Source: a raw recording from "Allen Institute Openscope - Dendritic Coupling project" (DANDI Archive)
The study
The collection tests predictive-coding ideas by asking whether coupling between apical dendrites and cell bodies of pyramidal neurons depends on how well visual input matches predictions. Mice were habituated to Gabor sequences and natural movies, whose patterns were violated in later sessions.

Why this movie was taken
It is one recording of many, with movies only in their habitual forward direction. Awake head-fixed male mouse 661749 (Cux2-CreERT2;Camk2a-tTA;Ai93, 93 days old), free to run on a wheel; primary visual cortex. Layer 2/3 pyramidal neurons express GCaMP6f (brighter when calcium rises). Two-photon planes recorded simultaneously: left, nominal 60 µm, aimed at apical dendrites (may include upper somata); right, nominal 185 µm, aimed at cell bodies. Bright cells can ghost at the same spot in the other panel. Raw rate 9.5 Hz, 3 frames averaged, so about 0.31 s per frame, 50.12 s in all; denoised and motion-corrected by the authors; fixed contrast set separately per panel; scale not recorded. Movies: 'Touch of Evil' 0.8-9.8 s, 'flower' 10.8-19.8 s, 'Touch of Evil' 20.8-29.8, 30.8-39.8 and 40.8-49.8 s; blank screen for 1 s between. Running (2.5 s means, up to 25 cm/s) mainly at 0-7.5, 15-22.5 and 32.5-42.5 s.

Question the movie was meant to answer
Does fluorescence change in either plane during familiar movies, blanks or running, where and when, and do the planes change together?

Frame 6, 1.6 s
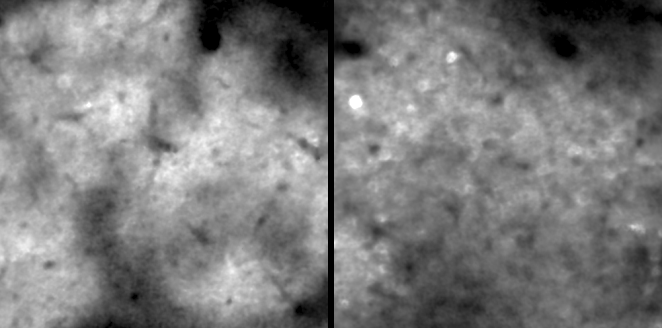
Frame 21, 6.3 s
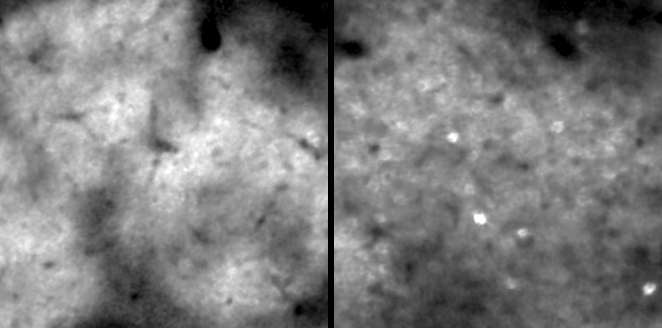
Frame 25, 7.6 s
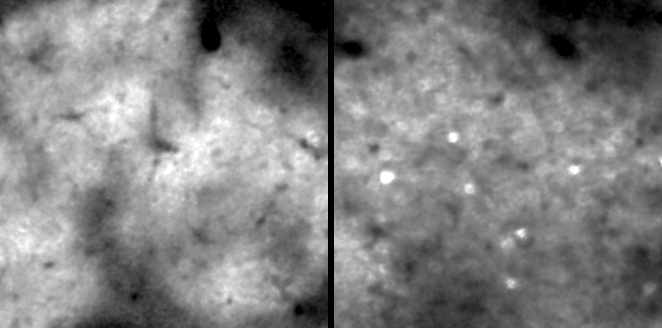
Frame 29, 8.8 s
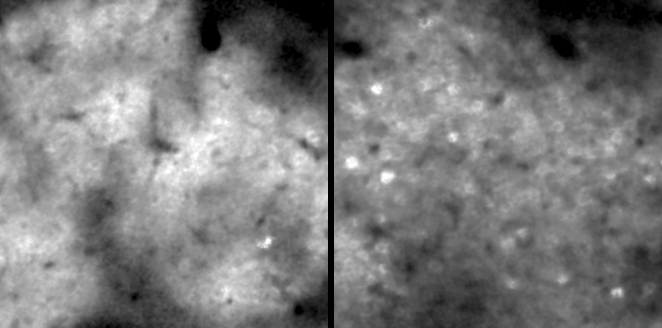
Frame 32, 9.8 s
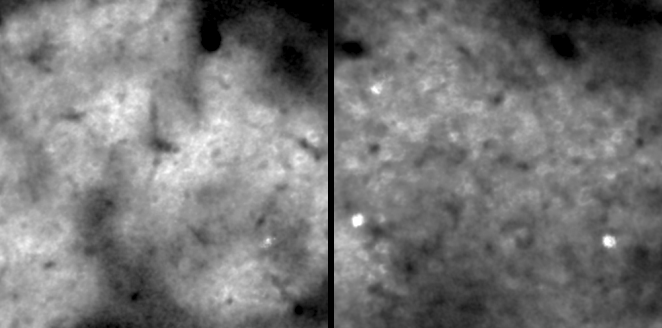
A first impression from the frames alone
Two-plane neuropil surge at one clip moment, only in showings with running. Seen: the diffuse signal of both planes rises sharply and briefly at about 7.9 s (roughly 9% apical, 11% deep) and again at about 37.8 s (roughly 7% and 8%), both about 7 s into 'Touch of Evil', with small apical spots flashing. At the same moment of the second and fourth showings (27.9 and 47.9 s) the neuropil stays flat, although individual somata still fire on schedule. Inference: running or arousal may gate a clip-driven input shared across depths, while single-cell spike timing needs less of that gating. The background predicts no such split between diffuse and somatic signals. There are only two showings of each kind, and a common-mode artefact would also affect both planes.

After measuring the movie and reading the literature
Two cortex-wide surges, with cells not spared
Two brief brightenings at both imaged depths of one mouse's visual cortex came about 7 s into a familiar film clip in two showings with running, but only 3 of the 25 cell bodies active then also fired in the two resting showings, so the proposed split between background glow and cell firing is not supported; the link to the clip and to running is unproven.

The tests that the claim needs most were negative or impossible. Locking of the background surge to the clip was not significant (2 of 28 shifts matched it in each plane), running explained the background only weakly here (r about 0.4, p 0.11-0.16), and vessel lumens are clipped to black. No calcium-insensitive channel, raw data or pupil trace was available.

Two surges are there. With somata and vessels masked, the background peaked at 7.9 s (7.3% shallow, 9.8% deep) and 37.8 s (6.1%, 7.8%), about 7 s into 'Touch of Evil', and these are the most prominent peaks of the movie. The step above the preceding plateau is only 2-4%. Of the two resting showings one had no rise and one a small bump. The first surge falls near the end of a run, and the deep background reached its minimum during another run.

They are probably calcium: residual motion is negligible, the rise is patchy and somata are recruited at the same time. Agreement between planes does not prove separate inputs, because crosstalk or out-of-focus light may contribute (same-place residual r 0.35).

The central inference, that cell bodies escape the gating, fails. Of 109 deep somata, 16 and 14 were active in this window with running, 4 and 2 at rest; 3 of 25 cells active in running were also active at rest. These few conspicuous cells probably made firing look preserved in still frames (inference). Nor are they simply the strongest: the six strongest fell silent at rest, so uniform gain with a threshold is too simple.

I favour population activity scaled or switched by state and partly driven by the clip (about 50%). Support: background and active-cell number covary (r 0.63), and the running showings share 5 somata where 2.1 are expected (p 0.03, post hoc). Chance coincidence of spontaneous, movement or gaze events is nearly as likely (about 40%): the two peak maps differ, a week later the same mouse showed no clear 7 s peak, and a mouse that never ran had a dozen comparable swings. The movie is 480 of 37,455 raw frames, so a coincidence could have been picked out; averaging and denoising would blur peaks but hardly create them.

The nearest opened paper, PMC5519560, already reports visually driven, field-wide, state-dependent V1 neuropil; PMC9020820 reports run-enhanced movie responses with preserved timing. What is left is an unproven instance in one mouse.

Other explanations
1) Spontaneous, movement- or gaze-related population events that coincide with the clip by chance: about 40%. For: 2 of 28 shifts match as well; two random times share clip phase within 0.31 s with p 0.05 before selection; frequent swings in Gabor and non-running movies; no clear repeat; differing peak maps. Against: 5 shared somata and clip-locked somatic time courses.
2) First reader's split (background gated by running, somata spared): about 3%. Against: 22 of 25 somata also drop out at rest, at every threshold tried (z 4: 23, 17 versus 6, 2; z 10: 10, 10 versus 3, 1).
3) Purely optical common mode or plane crosstalk: about 7%. For: L-R r 0.92; same-tile residual r 0.35, off-tile about 0; median ghost slope 2.9% from deep somata into the shallow plane; slight deep texture drop at frame 121; clipped lumens. Against: negligible shift, patchy rise, simultaneous recruitment of somata. Crosstalk and out-of-focus light may still cause part of the two-plane agreement.
4) Aberrant synchronous events reported in Ai93 lines (PMC5604087, abstract only): low; not testable at 0.31 s per frame.
5) Processing: 3-frame averaging and denoising blur events in time and could smooth or widen peaks, and might share signal between neighbouring frames, but are unlikely to create two field-wide peaks with different active cells. Excerpting matters more: this is 480 of 37,455 raw frames with 4 showings, so a coincidence could be selected. The panels are single planes, not projections.

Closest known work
Nearest: PMC5519560 (opened, passages). Neuropil in mouse V1 L2/3 is visually driven, more reliable than somata, coherent over at least 200 um and dependent on brain state. Same: field-wide, state-dependent neuropil. Differs: gratings, one plane, anaesthesia versus standing still. Left as new here: only an unproven instance with a familiar film, two planes at once, and running versus rest.
PMC9020820 (opened, passages): dLGN movie responses keep their time course between run and sit trials (example r 0.72) with higher rates in running. Differs: thalamic spikes, no neuropil.
PMC8397750 (opened, passages): V1 L2/3 movie responses are episodes stable in time with variable gain, not uniform within a neuron. Same: fixed clip times, variable size. Differs: somata across weeks.
PMC6974354 (opened, passages): in V1 layer 5, locomotion and stimulation raise activity without changing soma-dendrite coupling. Differs: layer 5 single cells, gratings.
PMC5030095 (opened, one methods passage; abstract): pyramidal visual responses increase with locomotion.
PMC5604087 (abstract only): aberrant events in GCaMP6 lines including Ai93.
PMC10860604 (abstract only): OpenScope somata versus dendrites, pattern violations.

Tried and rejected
Motion, defocus, duplicated frames: rejected. Uniform gain change in optics: unlikely from tile maps. Vessel-lumen control: attempted, uninformative because clipped. Background-soma split: rejected at z thresholds 4, 6 and 10. Clip locking of background: not significant. My own idea that the persisting cells are simply the strongest: rejected (3 of 9 strong cells persist, none of the top six). Repeat in another session of this mouse: not clear. Running as necessary for large two-plane swings: rejected by the non-running mouse.

